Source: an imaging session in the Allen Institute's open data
# Sideways glances and second looks: eight somatostatin cells in mouse visual cortex

The two largest signals in this patch of primary visual cortex came from cells that seem, on average, hardly to respond to pictures. Both were quiet for most of an hour of flashed photographs. They broke into bursts lasting seconds, about half of them just after the eye had jumped a few degrees to one side, and during those bursts they rose in the gaps between pictures. Five neighbours of the same genetic class responded to the pictures themselves, but four of them responded more to the second flash of a picture than to the first. Inhibition from this one cell class therefore probably arrived on several schedules, set by what was on the screen, what had just been there, and where the eye was pointing.

## The cells and the experiment

Somatostatin (Sst) cells are inhibitory neurons that mainly target the dendrites of pyramidal cells. Other work has shown that they pool excitation from nearby pyramidal cells, through synapses that strengthen with repeated use and so produce delayed inhibition (Stachniak et al., 2023). They inhibit, and are inhibited by, a second class of interneuron, the VIP cells. In visual cortex they respond more to familiar than to novel gratings (Hayden et al., 2021).

Eight Sst cells, called A to H here, were imaged 275 µm deep, around lower layer 2/3, in a five-month-old male mouse. They carried the calcium indicator GCaMP6f. The mouse had learned to report image changes with a different set of pictures, and this was its third session with the present eight. On this day it only watched, head fixed on a running disc, with no lick spout and no reward.

Each image appeared for 250 ms, followed by 500 ms of grey, and repeated until another replaced it. The hour held 357 changes and 174 omitted flashes. Five minutes of grey screen came before and after, and ten repeats of a 30-second film ended the session. The mouse ran during 23% of flashes, typically at 7 cm/s.

Activity is given as a percentage of resting fluorescence, after removing the glow of surrounding tissue. A bright background makes these percentages underestimates, and only roughly comparable between cells. Eye angles are approximate, and "left" means left as the eye camera saw it.

## 1. Five cells divide the pictures among themselves

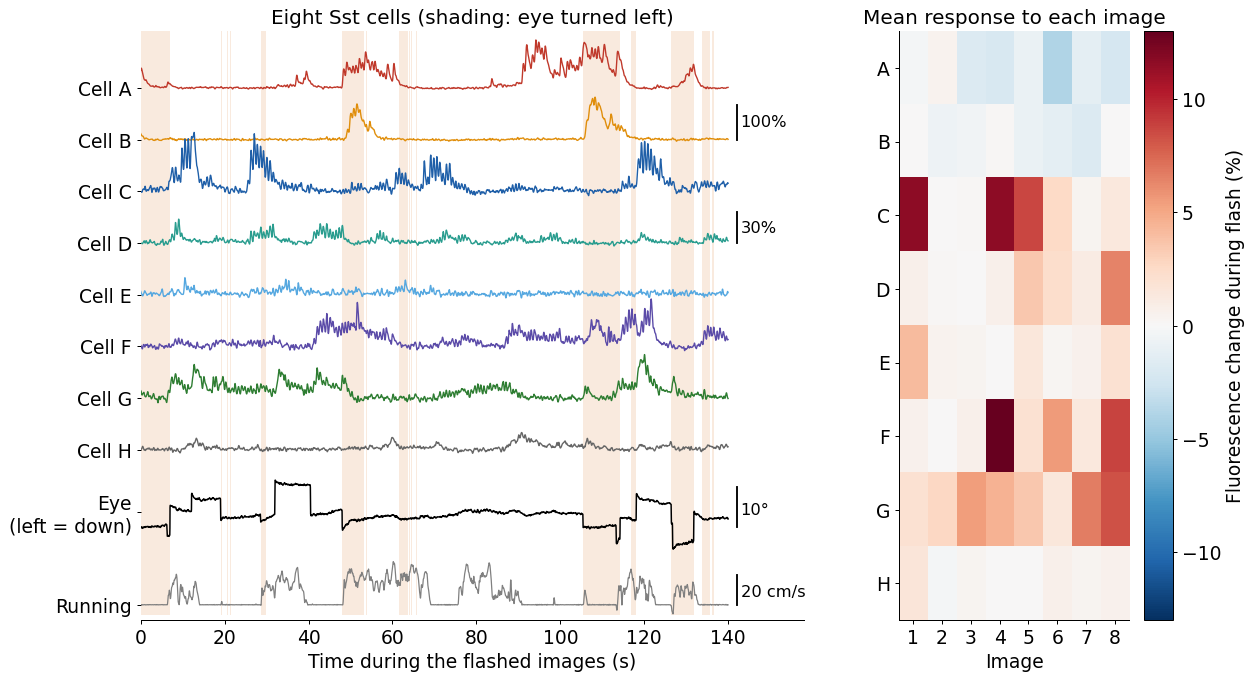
The traces show 140 seconds of activity, with A and B drawn on a coarser scale than the rest. Cells C to G rose by 4–14% with each flash of their best image. They reached half height 130–180 ms after its onset and peaked near 290 ms.

Each had its own preferences. One image drove E to more than half of its best response, two drove D and F, three drove C and four drove G. Only G responded clearly to all eight. Preferences held from the first half hour to the second (correlations of 0.85–0.98), but were barely shared between cells (mean correlation 0.13). The five cells together identified the image on 46% of held-out flashes, where chance is 12.5%.

When a flash was omitted, all five simply decayed. Only H, which responded weakly to images, crept upward, by about 1%. VIP cells are known to ramp up during omissions of familiar images, though hardly of novel ones (Garrett et al., 2020). The image-driven Sst cells here, viewing fairly new pictures, carried no such signal.

These cells are thus placed to supply image-specific inhibition. The probable reason is that each draws on a different set of pyramidal cells, or on a different part of the scene.

## 2. Two cells burst when the eye turns to one side

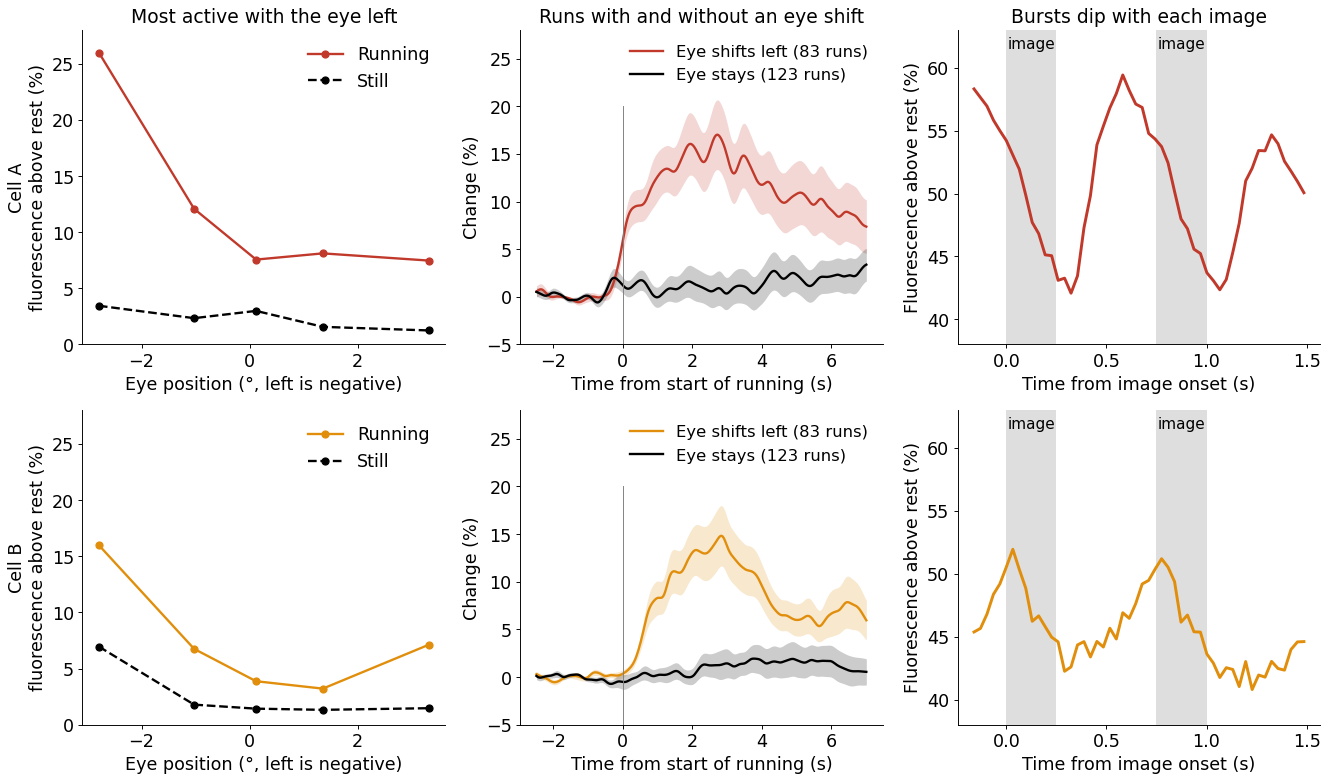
Cells A and B lay about half the imaged field apart, yet were often active together (correlation 0.40). Over the hour A produced 56 bursts above 30% and B produced 42. A typical burst lasted 2–3 seconds, the longest 25 seconds, and the largest exceeded 160%.

The eye made 203 rapid jumps, or saccades, of typically 5°. The three seconds after leftward saccades made up a tenth of the hour but contained the start of half of each cell's bursts. During the fifth of the time when the eye was furthest left, about 2° or more from its usual position, A was 3.9 times and B 4.5 times as active as otherwise. None of 1,000 time-shifted eye records produced so large a ratio, and the pattern held in both halves of the hour. The other six cells had ratios of 0.6–1.2.

Running is the obvious rival, because 89% of saccades came with movement of the disc. But the mouse also started many runs without moving its eye. In 83 starts with a leftward shift, A rose by 14% and B by 11%. In 123 starts without a shift, each rose by only about 1% or less. The difference survived matching the runs for speed and pupil dilation, and the brain moved about equally in both. Cell G, which follows running, rose by 5–6% in either case.

The two cells combined these influences differently. Cell A began to rise within about 130 ms of the saccade and, during the pictures, depended strongly on movement as well: with the eye left it averaged 26% during running but only 3% after five seconds of rest. On the opening grey screen it needed no running, averaging 36% with the eye left in a resting mouse. Cell B took about 650 ms, and remained sensitive to eye position in a still mouse more than five seconds after the last saccade (6% with the eye left, under 2% elsewhere).

The link was loose. Only 37% of the runs with a leftward shift raised A by more than 10%, and only 27% did so for B. Some large bursts came with no eye movement. Image, running and pupil together predicted 17% of A's variation and 1% of B's in held-out stretches; adding eye position raised this to 27% and 14%. Most of their activity remains unexplained.

## 3. Those bursts rise in the gaps between pictures

Within a burst, A and B moved on average in opposite phase to the other cells (right-hand panels above). Both fell while the image was on and reached a trough about 300 ms after its onset, just as C to G were peaking. Cell A then rebounded from 42% to 59%, peaking about 330 ms after the image vanished. Cell B climbed more slowly, from 42% to 51%, until the next image arrived.

Cell A's rebound seems to need a preceding picture. It rose by 7 percentage points in ordinary gaps, but fell by 8 after the 14 omissions that happened during bursts. The identity of the picture also mattered. With the eye left, A averaged between 3% and 31% depending on which image was being repeated. Cell B's overall level did not clearly depend on the image, but its dip was deep for some images and reversed for one.

Two mechanisms could tie such activity to gaze. One is a signal about the movement itself. Mouse visual cortex is known to receive a direction-specific saccade signal from the pulvinar nucleus of the thalamus (Miura and Scanziani, 2022), and saccades in head-fixed mice accompany attempted head turns (Meyer et al., 2020). The other is purely visual: turning the eye slides a different part of the scene into the cell's receptive field.

The session leans towards the visual account. Leftward saccades that ended in the left zone raised A by 17%, whereas those of similar size that ended short of it raised A by less than 1%. For B the landing point mattered less clearly (9% against 4%). Two of the image-driven cells also felt these small shifts: with the eye left, C's response to its preferred images halved and E's fell by four fifths, while D, F and G changed little. And during the film, B responded at one particular moment, reaching 66% on the five repeats with the eye left and 8% on the other five.

Against this, gaze also mattered when the screen was blank. Cell A followed eye position in the opening grey period (correlation 0.56 with leftward gaze), and B did so in the closing one (9% with the eye left, 1% otherwise). Each effect was weak in the other grey period. My guess is that a fixed feature, such as the edge of the screen, excites these cells when gaze brings it into place, and that most pictures briefly suppress them through other interneurons. No receptive fields were mapped, so a true eye-position or posture signal remains possible.

## 4. Four cells respond more to the second flash than the first

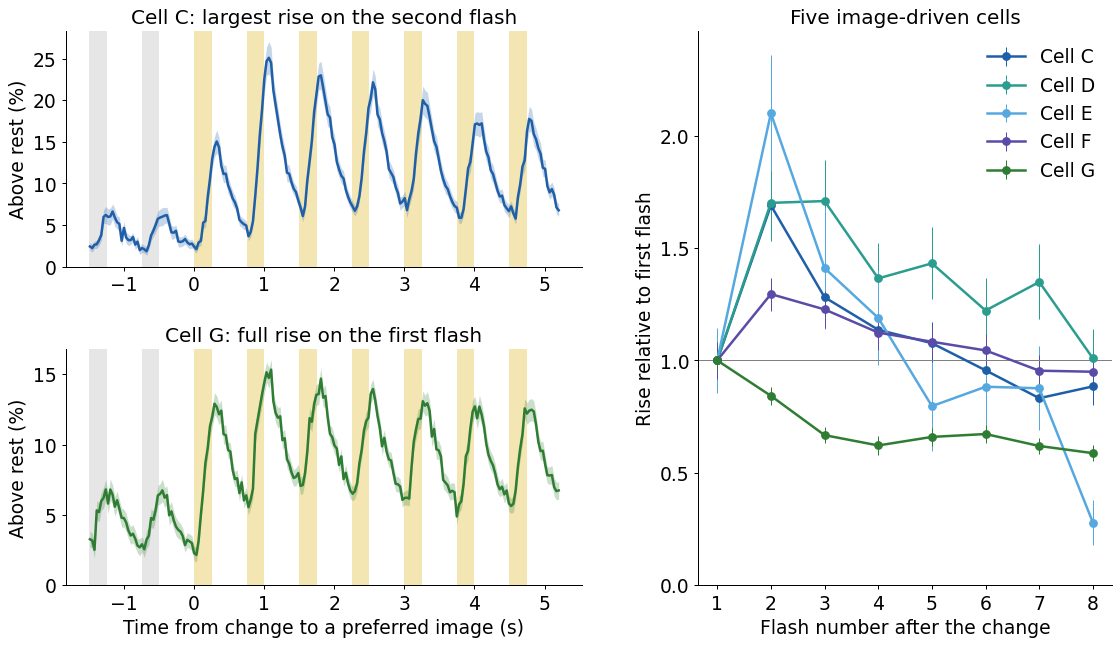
A cell that simply adapts should respond most when a picture has just changed. Cell G came closest: its rise was largest on the first flash of a preferred image and settled to about 60% of that. Allowing for calcium still decaying from earlier flashes, its first two responses were equal and the late ones about three quarters as large.

The other four grew instead. The second flash raised C and D 1.7 times as much as the first, E 2.1 times and F 1.3 times (42–128 changes per cell, each p < 0.001). Their second response also reached half height 20–45 ms sooner. The boost then wore off, and from the seventh flash onward responses were 25–76% of the second. These cells were therefore most strongly recruited about a second after the scene changed.

The boost persisted when the mouse was still, and when all eight images were counted. The pupil widened by about 2% after a change, but arousal is an unlikely cause, since G was sensitive to arousal and showed no boost. Calcium left from the first flash could exaggerate the indicator's response to the second. Allowing for the starting level reduced the effect, leaving it clear in C, D and E but uncertain in F. The larger response was no more informative: the five cells identified the image on 50% of first flashes and 52% of second flashes.

Both weakening and strengthening forms of adaptation are known among Sst cells (Heintz et al., 2022). Strengthening of their excitatory synapses is a natural explanation here, although it would have to outlast half a second of grey. An omission, which stretches that gap to 1.25 seconds, lowered the next response in D by about 40%. It did so in C and F only once leftover calcium was allowed for, and not clearly in E. An alternative is that VIP cells, which are known to be driven by unfamiliar images (Garrett et al., 2020), hold Sst cells back on the first flash. Either way, I would guess that a changed picture gets one pass through pyramidal dendrites before this inhibition reaches full strength.

## 5. Running amplifies most of the image-driven cells, but unequally

Running multiplied the response to preferred images by 2.2 in D and by 1.5 in F and G. All three effects survived allowance for the image, its number of repeats and the time in the session. Cells C and E seemed to change little, by factors of 1.1 and 1.3. But the eye was left twice as often during running, and leftward gaze weakened both cells. With eye position also allowed for, running multiplied C's response by about 1.4, while the effect on E remained uncertain. At a given eye position, all five responded slightly more when the pupil was wide in a still mouse (correlations of 0.13–0.26), which points to arousal as well as movement.

Cell G was nearly as much a reporter of state as of pictures. Running and pupil predicted 27% of its variation, and the image sequence 31%. In C to F, running and pupil predicted at most 10% and the images 23–58%. On the closing grey screen, running lifted G from 0.6% to 7%, while C to F moved by at most about 2 percentage points in either grey period.

In C, D and F, then, running mainly scaled an existing visual response, whereas in G it also supplied drive of its own. This agrees with reports that locomotion raises Sst activity during visual stimulation (Pakan et al., 2016; Dipoppa et al., 2018), and it goes against the simplest scheme in which running silences Sst cells through VIP cells. The scaling is probably inherited from more active pyramidal cells. Cell G may in addition receive stronger neuromodulatory input, which is a guess.

## 6. A blank screen engages different cells, and only at first

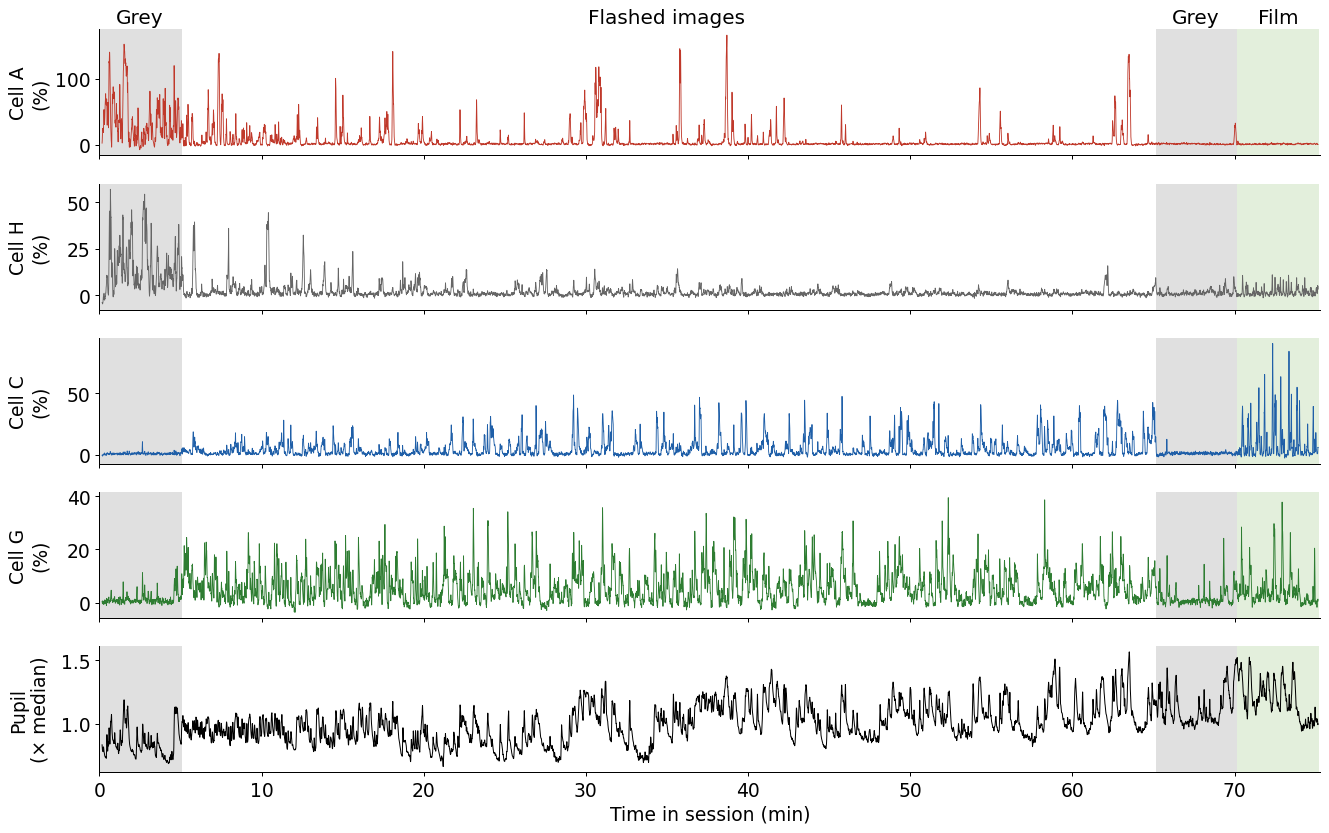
The five image-driven cells were almost silent without pictures, exceeding 10% for at most 4% of either grey period. What little activity they shared came around bouts of running; in the still mouse, their mean correlation was about zero.

Cells A and H behaved quite differently. Cell A was above 10% for three quarters of the opening grey period, and H for just over half. On the same grey screen an hour later, those fractions were 3% and 0.3%.

The mouse ran about equally in the two periods. Its eye was more often left at the start, but even with the eye left in both, A averaged about 40% early and 4% late. Nor had A faded from view, since it produced a 140% burst within two minutes of the closing period. Cell H did dim, so its decline is less secure.

Spontaneous Sst activity was therefore not a fixed baseline. The pupil was 30% wider in the closing period, so the animal's state had probably changed. Slow adaptation to the lit screen, or settling after being placed under the microscope, could also explain the loss. One session cannot separate these.

## 7. The film recruits cells that the still pictures barely reach

Seven of the eight cells followed the film reproducibly, with correlations between repeats of 0.60–0.73 in C to G, 0.51 in B and 0.37 in H. Cell A, the most active cell at the start of the session, did not respond at all.

The film changed which cells looked strong. Cell E peaked at 6% above rest for its best still image, or 13% on that image's second flash, but at 27% in the film. Cell B, which no still image drove on average, reached 37%. Cell C reached 52%, but its gain was less clear, because late in the hour its best image already gave 25% on average and 44% on second flashes. Cells F and G reached about the same levels with either stimulus. Sustained, moving input may suit synapses that strengthen with use. But calcium also builds up further over seconds than during a brief flash, and the film may simply have contained better features for these cells.

Repeats seen with a wider pupil evoked more activity in D to G (correlations of 0.71–0.88). The pupil narrowed and running ceased over the ten repeats, however, and only in G did the link clearly survive allowance for repeat order. In the other three, waning arousal cannot be told from habituation.

## What this session can and cannot say

Some apparent changes are probably optical. Over the hour C's image response grew 2.5-fold, D's halved and G's stayed constant. Their resting brightness above the surrounding tissue moved in step, rising about 80%, falling about 40% and holding steady. A slow shift of focus would do this, so these trends are not evidence of learning. Cells B and F overlap in the image, and some of B's signal leaks into F, but their opposite timing and different responses to the images mark them as two cells.

Eight cells in one mouse cannot establish subtypes or their proportions, and no pyramidal or VIP cells were recorded. What they show is that neighbouring Sst cells can be active at opposite moments of the same stimulus cycle, that most of the image-driven ones here peaked one flash late, and that a few degrees of gaze can go with a fourfold change in a cell's activity. Without the eye record, A and B would have passed for cells that respond erratically to running.

